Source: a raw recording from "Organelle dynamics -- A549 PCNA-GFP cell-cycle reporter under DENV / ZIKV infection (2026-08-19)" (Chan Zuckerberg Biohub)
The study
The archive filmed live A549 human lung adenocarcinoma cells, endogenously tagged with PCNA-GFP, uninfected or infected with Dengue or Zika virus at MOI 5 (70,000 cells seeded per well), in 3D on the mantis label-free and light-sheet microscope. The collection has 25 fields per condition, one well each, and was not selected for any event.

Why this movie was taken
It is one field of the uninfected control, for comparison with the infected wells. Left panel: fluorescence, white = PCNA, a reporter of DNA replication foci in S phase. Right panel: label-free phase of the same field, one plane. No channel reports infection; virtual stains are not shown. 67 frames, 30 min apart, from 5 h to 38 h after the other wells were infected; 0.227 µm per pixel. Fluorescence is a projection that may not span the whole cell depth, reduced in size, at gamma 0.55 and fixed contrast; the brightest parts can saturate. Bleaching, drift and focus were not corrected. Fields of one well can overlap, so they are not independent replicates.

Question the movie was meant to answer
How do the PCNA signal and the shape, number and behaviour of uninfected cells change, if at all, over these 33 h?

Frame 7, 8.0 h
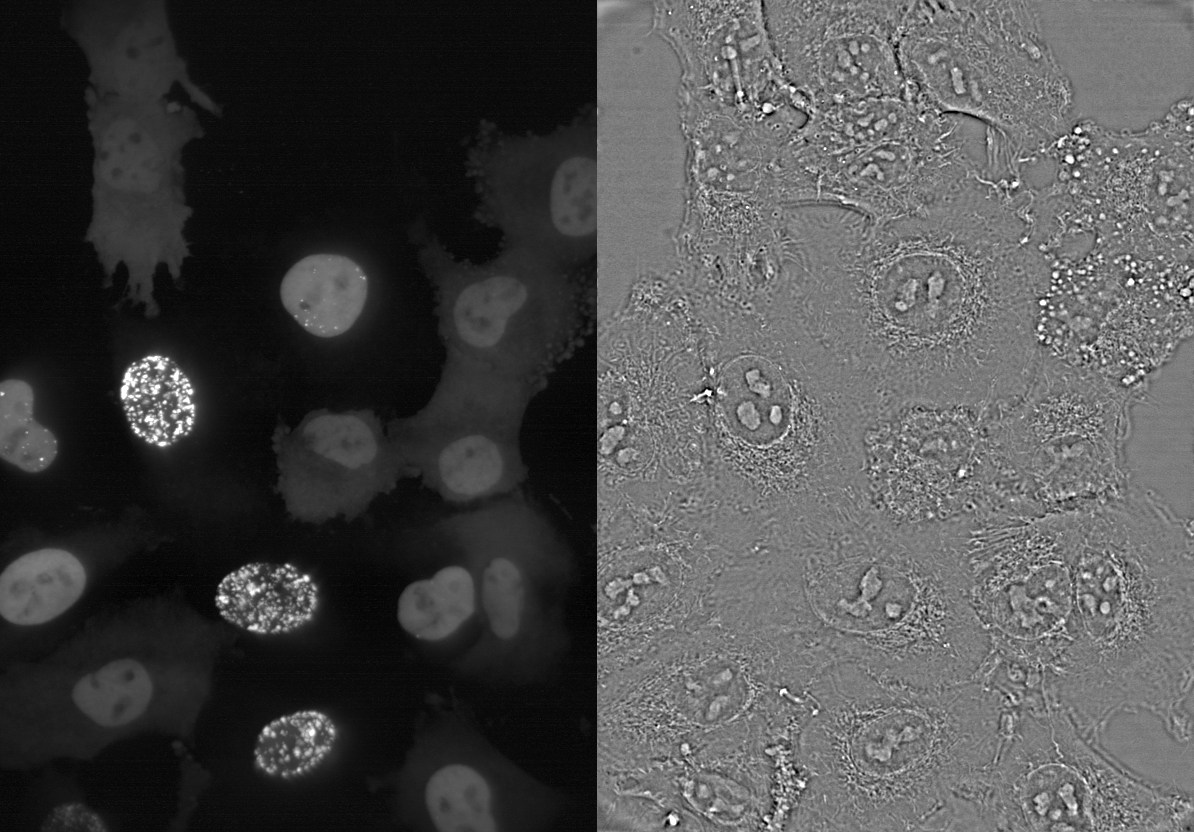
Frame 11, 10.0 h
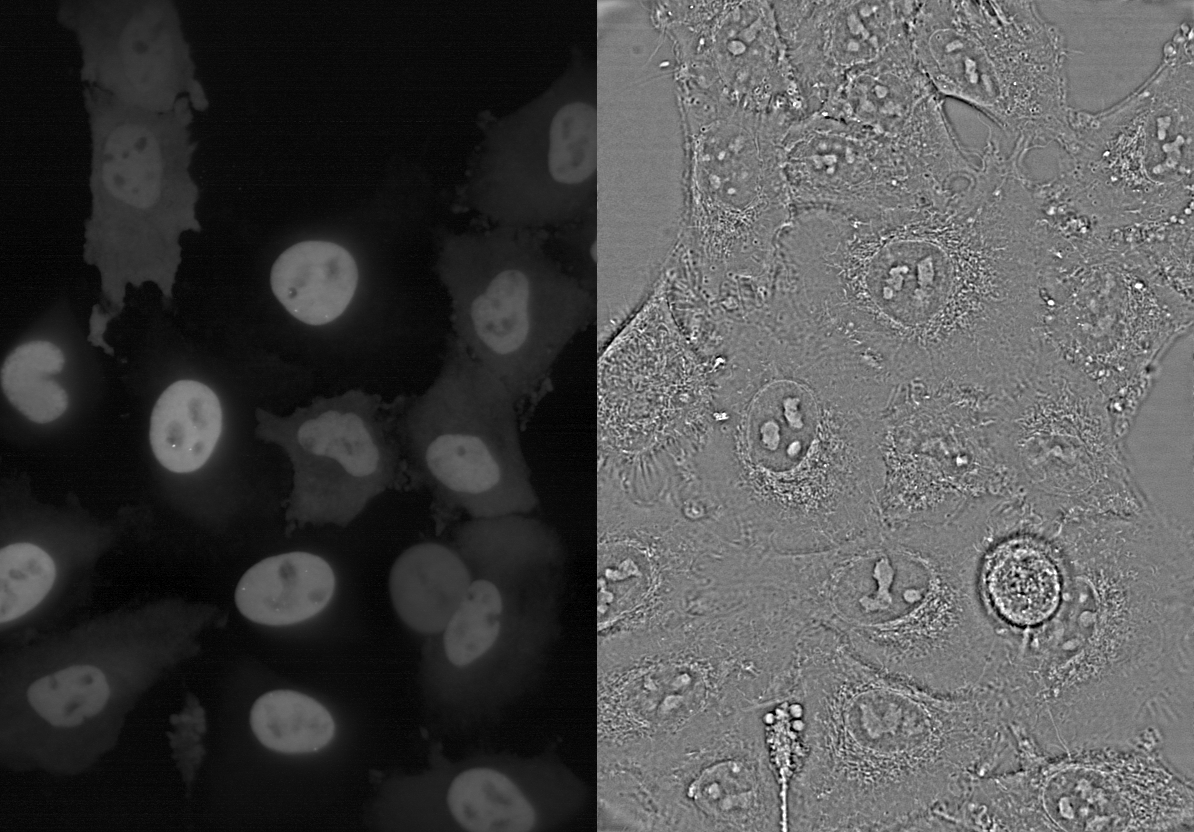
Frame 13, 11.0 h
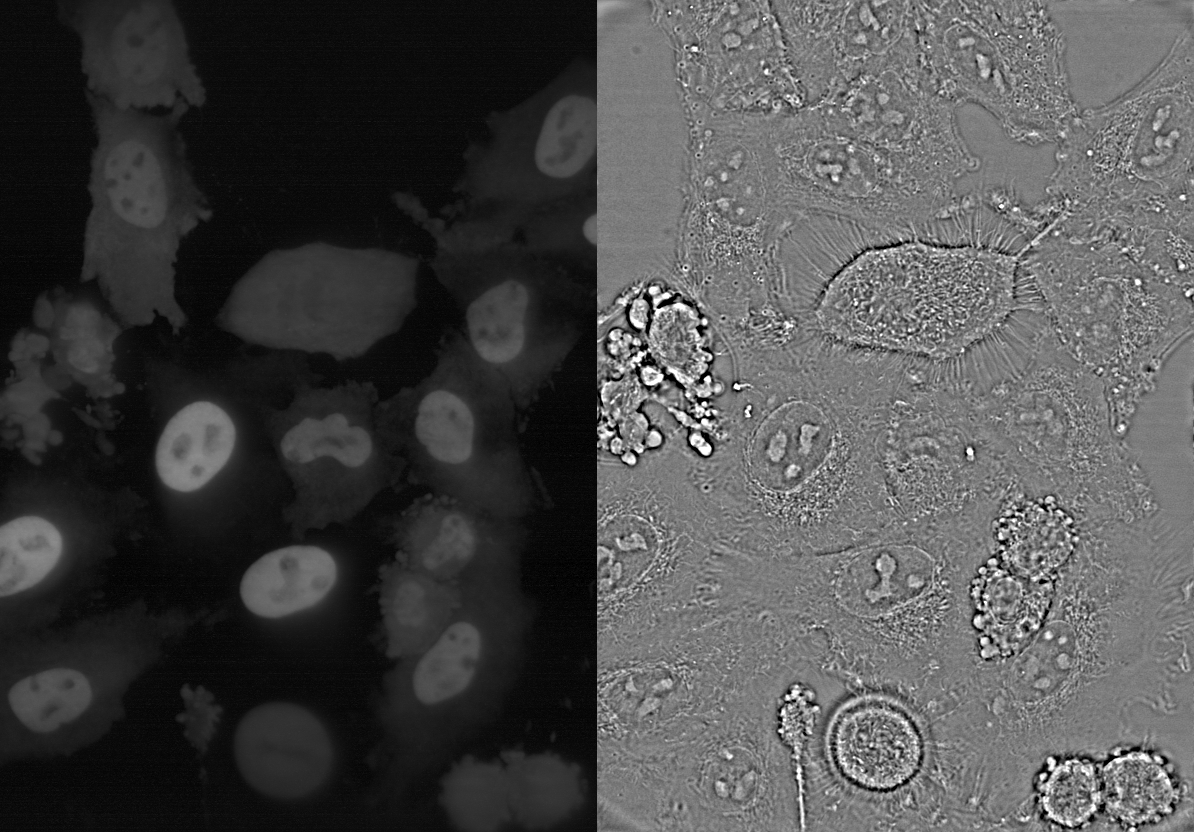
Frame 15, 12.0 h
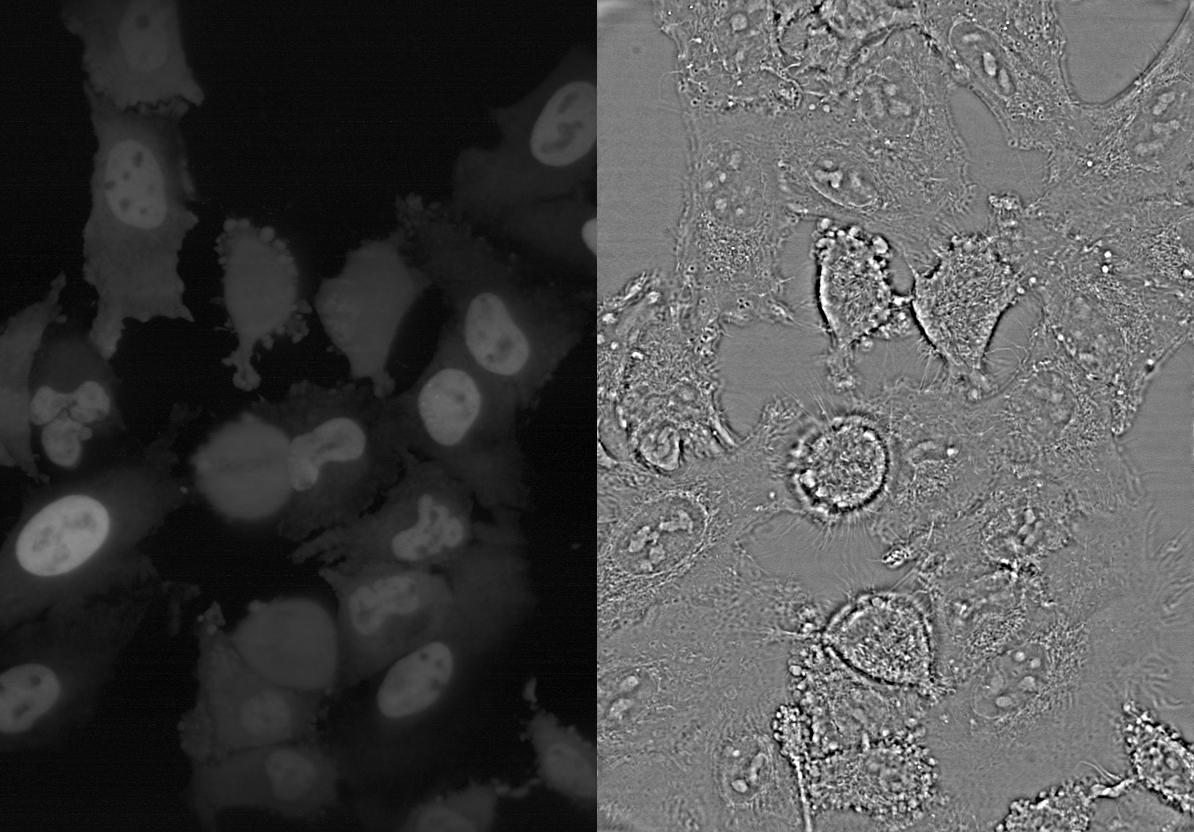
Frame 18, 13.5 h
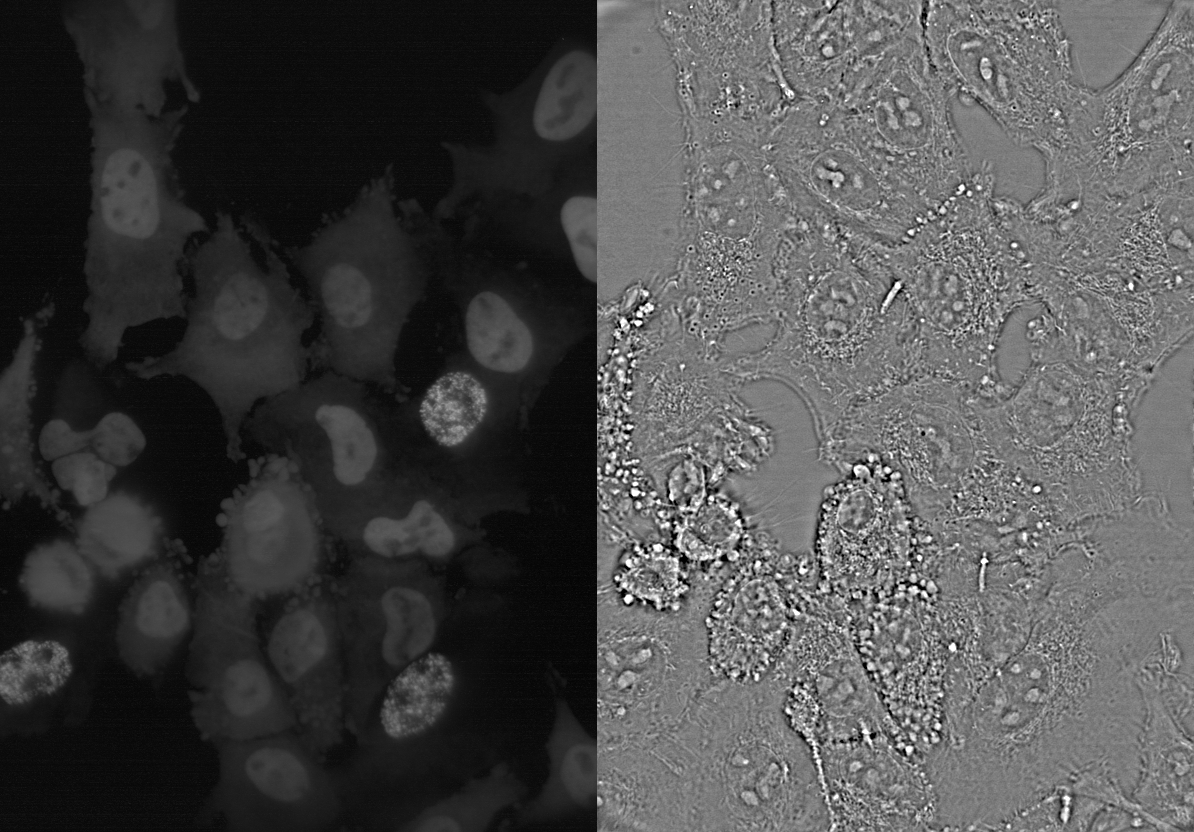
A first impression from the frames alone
PCNA dots that last through a mother's G2 precede two daughters that never replicate. After its foci collapse at 8.0 h, the round upper nucleus still appears to hold small rim and perinucleolar dots at 9.5 and 10.5 h, one frame before its envelope breaks down at 11.0 h. In its bright neighbours the dots are fewer or gone by 10.0-10.5 h. Both of its daughters then stay smooth for 26 h and one grows a nuclear bud, while most other daughters re-enter S phase. Under-replicated DNA carried through mitosis is known from other work to favour p53/p21 quiescence in daughters. The mother-daughter link here is inference from one family.

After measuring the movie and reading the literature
Lingering replication dots; a link to stalled daughters unproven
One uninfected lung cancer cell kept three dots of a DNA-copying protein until its last image before division, and neither daughter was seen to copy DNA in 26 hours, but cells without such dots also had stalled daughters, so a link is not shown.

The tests that the causal claim needs, EdU for synthesis and p21 or 53BP1 in the daughters, cannot be run on this movie. The one that could be tried, whether late dots predict daughter fate, was small, unblinded and depends on the cut-off. So the cause is untested and the correlation is not established.

PCNA gathers where DNA is copied and disperses afterwards. In mother U, late-S foci collapse at frame 7, but 12, 7, 4, 3, 3 and 3 spots remain through frames 7-12. The last ones, on a nucleolus and near the rim, move with the nucleus. The envelope is gone one frame later; survival of dots into mitosis cannot be told. Three neighbours lost theirs earlier, though one again crossed the threshold weakly in its last frame. Both of U's daughters stayed smooth for about 26 h at the sampled frames. The bud on one appeared about 8.5 h after division. The observation stands, in one family.

Other control movies of this well do not repeat it in full. X kept spots to its last G2 frame: one daughter entered S about 12 h after division, the other had not by 16 h. Y kept faint dots to about its last frame: one daughter entered at about 17-18 h, the other had not by 21 h. Z had a spot one frame before its last, and both daughters replicated within about 8 h. Two silent daughters were thus seen in 0 of these 3.

Conversely, two spot-free other5 mothers each had one daughter silent for 22-26 h, another dot-free mother's daughter waited about 20 h, and a binucleate cell stayed smooth while in view. Dots are neither necessary for a stalled daughter nor sufficient for two.

My by-eye grouping gave 4 of 6 non-replicating daughters against 2 of 13 (p 0.046). But it treated Y and Z differently although the counter gave them the same last two values. Consistent rules give 3 of 4 against 3 of 15 (p about 0.07) or 4 of 8 against 2 of 11 (p about 0.32), worked by hand, with sisters not independent.

The nearest paper opened, PMC5364389, already shows that natural S-phase damage in a mother can arrest one or both daughters; PMC11876327 extends p21-dependent quiescence to TP53 wild-type lung cancer lines. Untreated controls in PMC9226383 barely showed G2 synthesis, which argues against unfinished DNA here. Only the use of late-G2 dots as a predictor would be new.

The projection would not have made U's dots, but may hide dots in other nuclei. I put chance plus common quiescence at about 72% and a causal link at about 20%.

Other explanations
1. Dots mark unfinished or repairing DNA whose inheritance favours p53/p21 arrest. About 20%. For: dots lie at nucleolus and rim and move with the nucleus; the direction of all three counts. Against: only the by-eye division is below p 0.05; sisters differ in X and Y; Z's daughters cycle quickly; stalled daughters without dots. Untested and untestable here: EdU (synthesis), p21, 53BP1.
2. PCNA stored or retained on finished DNA. Cannot be separated from rival 1 with this reporter; either could give the same picture.
3. Mitotic error, ploidy or crowding causes the arrest. About 6%. L's failed cytokinesis shows such cases exist; U's division looked bipolar at the sampled frames and its bud came about 8.5 h later. Not measured.
4. Projection or processing artefact. Under 3% for U's dots being there: they persist over 4 frames, move with the nucleus and exceed noise; gamma changes their contrast but would not create them. More serious for the comparison: the projection may miss depth, so "dot-free" mothers may be misclassified, and 30 min sampling can miss a short event.

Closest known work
Nearest: PMC5364389 (Barr 2017, passages opened). RPE1, endogenous mRuby-PCNA and p21-GFP: natural S-phase damage raises p21 in mother G2 and daughter G1; in 16% of sister pairs both arrest, in 14% one. Same: mother's S phase biases daughters. Differs: cell line; in the passages read, late-G2 PCNA dots are not used as a predictor. What is left as new is only that possible predictor, and it is not shown here.
PMC11876327 (passages opened): p21-dependent quiescence downstream of replication stress in TP53 wild-type NSCLC, A549 mRuby-PCNA included. No residual-dot count in the passages read.
PMC9226383 (passages opened): synthesis runs through G2 into early mitosis under mild stress; in untreated controls EdU foci were barely detected in G1 daughters of G2-labelled mothers, which speaks against unfinished synthesis in unstressed cells. EdU in fixed cells, not PCNA dots.
PMC4956615 (abstract only): PCNA retained on DNA into G2/M causes instability in elg1 yeast.
PMC5464964 (abstract only): endogenous PCNA as a cell-cycle reporter, including quiescence.

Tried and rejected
Debris or noise: rejected for U. Frame repeats: none. Dots into mitosis: not separable from noise. A first detector counted nucleolar edges and was replaced. The automatic list missed U and L, which rest on seeded tracking.
Left out of the counts: L (binucleate); Q (one spot in its last frame, multilobed product, lost from view); the main mother ending at frame 52 (3 spots in its last frame) and the other3 mother ending at frame 61 (1 spot), both with too little follow-up; the other3 mother dividing at frames 43-44 (spot one frame before its last; daughters smooth for up to about 11.5 h); single daughters of M, LL and the other5 mother ending at frame 19, lost early. These omissions could move the result either way.
Fates were scored by eye on sampled frames, not blind to dots; Y's daughters were followed across 1.5-2.5 h gaps in a crowded area.
Not run: blind scoring, all 25 fields, lineage tracks, infected wells, EdU/p21/53BP1.

